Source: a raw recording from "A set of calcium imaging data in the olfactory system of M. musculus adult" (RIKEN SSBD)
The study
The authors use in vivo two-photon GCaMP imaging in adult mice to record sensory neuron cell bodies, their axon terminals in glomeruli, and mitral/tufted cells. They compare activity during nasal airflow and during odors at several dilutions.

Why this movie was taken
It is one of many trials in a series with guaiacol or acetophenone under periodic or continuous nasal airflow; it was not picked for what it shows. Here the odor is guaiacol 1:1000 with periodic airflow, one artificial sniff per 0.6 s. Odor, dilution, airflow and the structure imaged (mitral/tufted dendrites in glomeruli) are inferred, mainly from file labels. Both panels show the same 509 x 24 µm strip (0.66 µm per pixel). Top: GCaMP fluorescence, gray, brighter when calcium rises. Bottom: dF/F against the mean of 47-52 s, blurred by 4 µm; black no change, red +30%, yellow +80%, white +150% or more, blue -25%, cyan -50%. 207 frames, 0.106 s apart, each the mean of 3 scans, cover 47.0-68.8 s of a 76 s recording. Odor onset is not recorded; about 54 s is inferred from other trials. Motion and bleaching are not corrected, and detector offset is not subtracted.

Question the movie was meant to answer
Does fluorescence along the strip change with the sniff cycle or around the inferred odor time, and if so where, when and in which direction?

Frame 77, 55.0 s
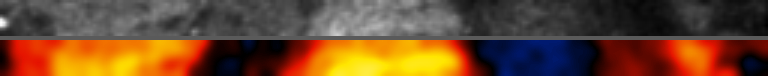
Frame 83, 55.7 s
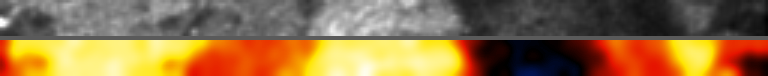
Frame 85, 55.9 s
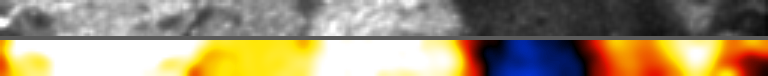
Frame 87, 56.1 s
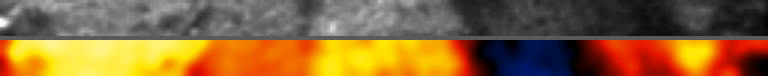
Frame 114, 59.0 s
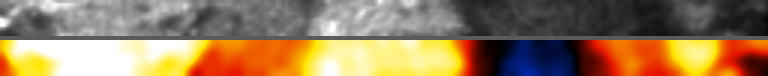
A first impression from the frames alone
Odor moves the sniff phase of a glomerulus it does not excite. Seen in frames: the patch misses its clean-air peaks near 55.2 and 55.8 s, dipping about 17% and 12% below its mean while its neighbours burst. By 58.5-58.6 s it instead peaks 10-13% above its mean, between their volleys. Its dips recur at 59.0, 60.0 and 60.7 s, and its old schedule returns after odor. Inference: odor appears as a timing change rather than a simple gain or loss. Inhibition timed by active neighbours, or retimed and reduced sensory input, could each produce it.

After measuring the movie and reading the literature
Odor pulses impose a counter-rhythm on one glomerulus
In five of five trials from one strip, one glomerulus dimmed while its odor-excited neighbours burst and brightened between their bursts, and in the two trials without an air rhythm it gained this counter-rhythm from a flat start; the cause was not tested.

What is missing comes first: no recording of sensory input, no blocker, no airflow trace. The cause is therefore untested, and everything below concerns one glomerulus in five trials of one strip.

In clean periodic air the glomeruli in this strip glow and dim once per 0.6 s sniff, and the patch peaks a quarter cycle before its neighbours. Guaiacol makes the neighbours burst. The patch instead falls to -28% where its clean-air peak was due, and dims during each burst and brightens between bursts. The first reader saw this correctly. The inversion is there from the first cycle; what changes slowly is mean level, from -19% to about zero.

Scattered light would move with the neighbours, and subtracting an estimate of it enlarges the effect. The flip is sharp at the patch borders. Averaging three scans per frame blurs timing but cannot invert one patch. Motion in trial 116 could not be verified.

The phase relative to the middle glomerulus changes in 3 of 3 periodic trials, with 8, 9 and 9 of 9 odor cycles beyond every clean cycle. The size is modest here by that reference: -0.25 to -0.345, because odor also advances the neighbours. Against three other glomeruli it reaches -0.39 to -0.44. Relative phase recovers after odor; absolute phase stays slightly early.

The continuous-air trials say most. In 2 of 2 the patch has no rhythm above noise before odor, then gains a 19-22% rhythm when odor is pulsed, near antiphase in 18 of 18 cycles. In a held-out test this waveform predicts the periodic-air odor rhythm far better (0.44-0.81 of variance) than the clean-air waveform does (0.04-0.39). I first read the response as this plus one third of the airflow rhythm. The test supports an added airflow part in only 1 of 3 trials, so I withdraw it as a rule.

Pulsed suppression with recovery fits best: mean suppression at onset, and an overshoot of 36-71% at offset in 5 of 5. Against it, peaks rise above the flat baseline in continuous air, so weak excitation or out-of-focus light may add. Bulb inhibition and suppression of sensory neurons both remain open. A pressure pulse with each odor pulse is not excluded.

The nearest paper I opened shows suppressed mitral/tufted tufts whose suppression is abolished by glutamate blockers. Left as new, in the passages read, is the antiphase rhythm with and without a prior airflow rhythm. Odor phase coding is the probable source paper's subject by its title; I could not read it. This is a clear repeat within one glomerulus of a known kind. Imaging its sensory terminals in both airflow modes would decide the mechanism.

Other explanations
1. Odor directly suppresses this glomerulus's sensory neurons, with rebound. Fits the same waveform and the offset overshoot. Two odors giving the same pattern is only weak evidence against. Needed test: sensory terminals in the same glomerulus; not available. About 0.25.
2. Retiming of the airflow rhythm. Against: 2 of 2 continuous trials had no rhythm to retime, and clean-air waveforms predict poorly, though the test used fixed phase. For: a single stable phase; a clean-air part remains in 119. A pressure pulse in 'Con' trials would weaken this exclusion. About 0.1.
3. Weak late odor excitation between bursts. For: peaks at +38-39% and a positive late mean in 118 and 114. Against: dips come first, and out-of-focus light may lift the peaks (dark gap about fivefold). About 0.1, or as an addition.
4. Scatter, motion, detector effect. Scatter has the wrong sign; columns on both sides stay in phase with each other; the dark gap rises rather than undershoots. Motion could not be measured in 116 and was larger in 115 (0.57 px). About 0.02.
5. Odor advances all glomeruli (0.07-0.22 cycle). Real: about two thirds of the patch's absolute shift in 119 by the middle reference. It does not explain the change relative to four of four reference glomeruli.

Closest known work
Nearest opened: PMC8578712 (passages). Mitral/tufted tufts imaged with GCaMP6f by two-photon show odor suppression that persists under a GABA-B blocker; glutamate blockers eliminated suppressive responses. Same: structure, method, suppression. Left as new in what I read: the suppressed glomerulus is rhythmic and antiphase, and shows it with or without a prior airflow rhythm.
PMC12236928 (passages): output cells of later-activated glomeruli are inhibited by earlier-activated ones. Differs: awake, no airflow comparison.
PMC5179112 (passages): sensory input shifts mitral-layer activity across the breathing cycle, modelled with periglomerular inhibition; inhibitory effects occur at all phases. Differs: single units, optogenetics.
PMC6367436 (passages): strong lateral inhibition is scarce, mostly in cells locked to the first half of the cycle. Fits an early patch, but scarcity counts against assuming it.
PMC11908152 (passages): suppressed mitral/tufted glomeruli, more so as excitation grows; no sniff phase seen.
PMC7378796 and PMC3610170 (passages): sniff locking; no phase inversion seen.
Iwata 2017: not opened, likely the same data.

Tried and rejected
Scatter: subtracting half or all of the dark-gap signal strengthens the effect. Gradual phase drift during 119's odor: rejected; in 116 phase does drift, 0.82 to 0.75. Two-component sum with one third airflow rhythm: withdrawn as a general claim after the held-out test; block-resampled intervals there are approximate and wide. Negative control, continuous clean air: patch amplitude below the noise floor.
Motion: small in 119, 118, 114. Image registration failed in 116 (2.3 and 3.0 px SD), and a column-profile retry gave disagreeing shifts (-1 and +7 px), probably edge brightness, so 116 is unverified.
Processing: each frame averages 3 scans over 0.106 s, one sixth of a cycle. This softens amplitude and limits single timings to about 0.1 s, but treats all columns alike and cannot invert one patch. The 4 µm blur is only in the color panel, which I did not measure. Detector offset lowers percentages, not phase. The excerpt ends before 76 s, so late recovery is unseen.

